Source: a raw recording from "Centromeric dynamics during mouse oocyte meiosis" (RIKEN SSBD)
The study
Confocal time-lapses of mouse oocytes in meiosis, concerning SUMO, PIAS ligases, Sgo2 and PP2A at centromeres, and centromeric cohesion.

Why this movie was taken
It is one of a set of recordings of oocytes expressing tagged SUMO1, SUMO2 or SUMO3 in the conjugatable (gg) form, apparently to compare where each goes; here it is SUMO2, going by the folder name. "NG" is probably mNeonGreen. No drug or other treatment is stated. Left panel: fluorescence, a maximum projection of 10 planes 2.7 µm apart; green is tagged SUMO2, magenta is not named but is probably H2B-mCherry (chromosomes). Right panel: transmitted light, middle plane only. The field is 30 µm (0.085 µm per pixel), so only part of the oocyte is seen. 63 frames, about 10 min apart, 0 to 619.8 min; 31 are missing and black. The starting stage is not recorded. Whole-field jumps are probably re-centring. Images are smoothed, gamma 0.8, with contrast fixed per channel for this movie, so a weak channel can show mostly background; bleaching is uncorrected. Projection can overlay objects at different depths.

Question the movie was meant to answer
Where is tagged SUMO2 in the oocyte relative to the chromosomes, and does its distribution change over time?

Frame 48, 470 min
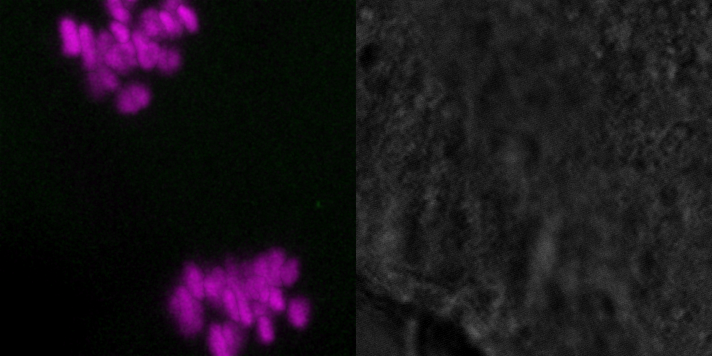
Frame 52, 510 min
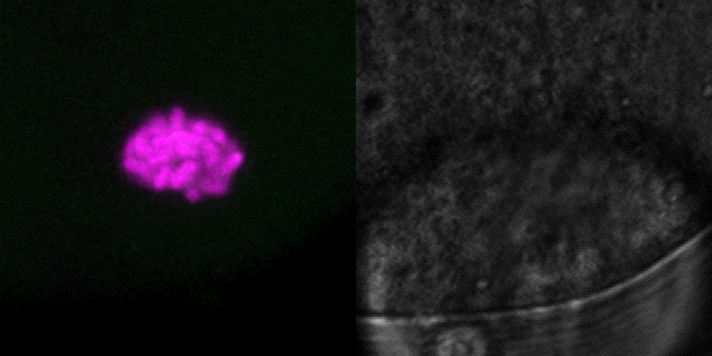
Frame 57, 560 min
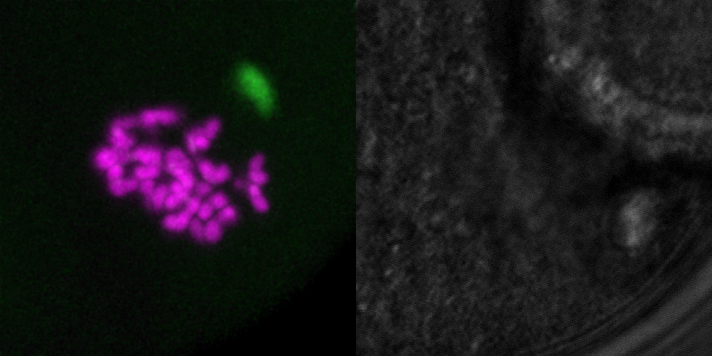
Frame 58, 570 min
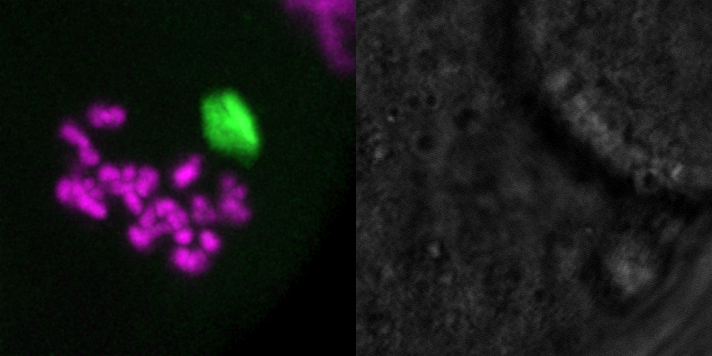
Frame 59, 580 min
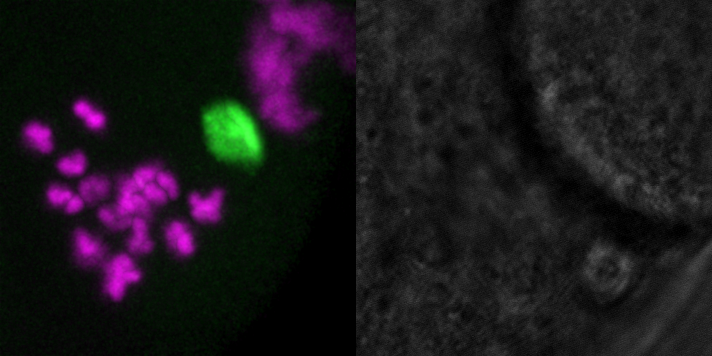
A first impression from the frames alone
Tagged SUMO2 coats chromosomes only at the meiosis I to II transition, then shrinks to foci and disappears. Frames: in prometaphase I bright H2B carries no clear SUMO2 signal. At 470 min there is at most a weak excess. At 510-540 min the compact clump carries about twice the surrounding SUMO2, at 560 min about twenty foci remain, and by 600-620 min none is detectable. Established: SUMO ligases and SENP proteases act in oocytes, and centromeric cohesion must survive this window. Inference: a burst of conjugation or reduced SENP activity as CDK1 falls, ending when CDK1 rises again; the last foci may be centromeric. Crowding of dyads could inflate the first phase but does not easily explain the later discrete foci.

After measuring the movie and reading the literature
SUMO2 marks chromosomes between two egg divisions
Around the end of the first division of a mouse egg cell, a small protein tag called SUMO2 gathers on the chromosomes for a while and then fades (4 of 4 SUMO2 oocytes); this is very probably the published result for which the movies were made.

What could not be tested comes first: no movie opened has a centromere marker, a non-conjugatable SUMO, or a changed enzyme or CDK1. Conjugation, centromere identity and mechanism are therefore inference.

Between its two meiotic divisions a mouse oocyte must keep sister chromatids joined. The first reader saw tagged SUMO2 coat the chromosomes in that interval, shrink to spots and vanish. A temporary gain is real. In the main movie green excess per H2B is 0.001-0.006 in meiosis I, 0.012 just before anaphase, 0.055 at 510 min, 0.020 at 560 and 0.004 at 620. Compared only in pixels of equal H2B brightness it still rises about four-fold, so crowding or bleed-through is not enough. Peaks on chromosomes go from 2-5 around anaphase to 23-29 at 540-560 min and 2-10 at the end; the 10 at 610 min are against a smooth loss. Shifting one channel removes the match.

All 4 of 4 SUMO2 oocytes rise and fall. The order coat then foci is clear in only 2 of 4; foci counts in L9 fail their background control. The one SUMO3 oocyte rises, but still has 9 foci when its movie ends.

Three results go against the first reading. SUMO2/3 is also on chromosomes soon after nuclear envelope breakdown in 4 of 4 other SUMO2/3 movies, so 'only' is wrong. The rise starts, weakly and sometimes as foci, before the chromosome sets part. And SUMO1 rises diffusely too, to the same excess per H2B as main, though smaller relative to its cytoplasm and without foci.

Could the data handling make this? A maximum projection does not add planes, but out-of-focus light does add, and may inflate the compact coat. Smoothing could make spots from noise, but cytoplasm in main gives 0-0.2 against 1.9-2.9 peaks per 1000 pixels. Black clipping means early 'absence' is 'below display'. Missing frames (49-51, 53-54) hide the true onset and peak.

The source is very probably Ding et al. 2018, whose title names a post-anaphase SUMO pathway maintaining centromeric cohesion (reference); it could not be read. The nearest paper opened, PMC12436617, summarises it as SUMO and PIAS being needed for pericentromeric cohesion after anaphase I. Fixed-cell staining in PMC11496499 finds SUMO-2/3 on chromosomes from GVBD through MII. What is seen is a rediscovery; little is left as new.

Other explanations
1. Crowding of a constant coat: 0.05 as sufficient cause; at equal H2B brightness green still rises about four-fold (1.48 to 6.17) and foci persist as dyads spread. It may inflate the coat partly, since out-of-focus light adds up. 2. H2B-mCherry bleed-through: 0.01; same test. 3. Free SUMO or fluorescent protein held in the compact mass: 0.1 for the coat, raised because SUMO1 also shows a diffuse rise; it does not explain foci. 4. More expression with time: cytoplasm climbs while chromosome signal falls, so it cannot explain the loss, though it can lower contrast of the last weak foci. 5. Constant dim coat hidden by black clipping: cannot be excluded in frames 8-12; excluded as the whole story by later metaphase frames with surroundings above black. 6. Smoothed noise making foci: 0.02 in main; background density 0-0.16 against 1.9-2.9 per 1000 px. 7. CDK1/SENP burst: untested.

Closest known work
Nearest paper opened: PMC12436617 (passages): cites Ding 2018 for SUMO and PIAS being required for pericentromeric cohesion after anaphase I, targets unknown; same stage and pathway, no SUMO imaging in the passages. PMC11496499 (passages): fixed mouse oocytes, SUMO-2/3 on chromosomes after GVBD, at pre-MI, MI, AI and MII; agrees on early and anaphase signal, differs at MI and MII where this live reporter is weak. PMC8206635 (passages): review, SUMO2/3 at centromeric regions at MI and MII. PMC4616058 (passages): SUMO-2/3 concentrated at centromeres; SENP3 loss lowers conjugates. PMC9194678 (passages): SUMO2/3 stained near MII chromosomes, cites Ding. Not opened: Ding et al. 2018 itself (no PMC id). Left as possibly new: only the live time course of the decay and its likeness to the loss after envelope breakdown.

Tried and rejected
Chromosome/ring ratio of a check fails from frame 58 because the bright green body by the polar body enters the ring; redone with it masked. Early ratios above 1.2 rejected as black clipping. My first statement that SUMO1 has only a faint excess was too strong and is corrected. L9 frames 47-52 and L14 frame 50 foci counts rejected (background also full of peaks). In L12 and SUMO3 the set that appears to be in the polar body scores lower than the egg set (0.012 vs 0.045 at L12 frame 49; 0.021 vs 0.054 at L22 frame 61), but depth is not matched and set identity is inferred, so not claimed. Levels not compared between movies in absolute units (contrast differs). One SUMO3 and one SUMO1 oocyte only (five-movie limit).

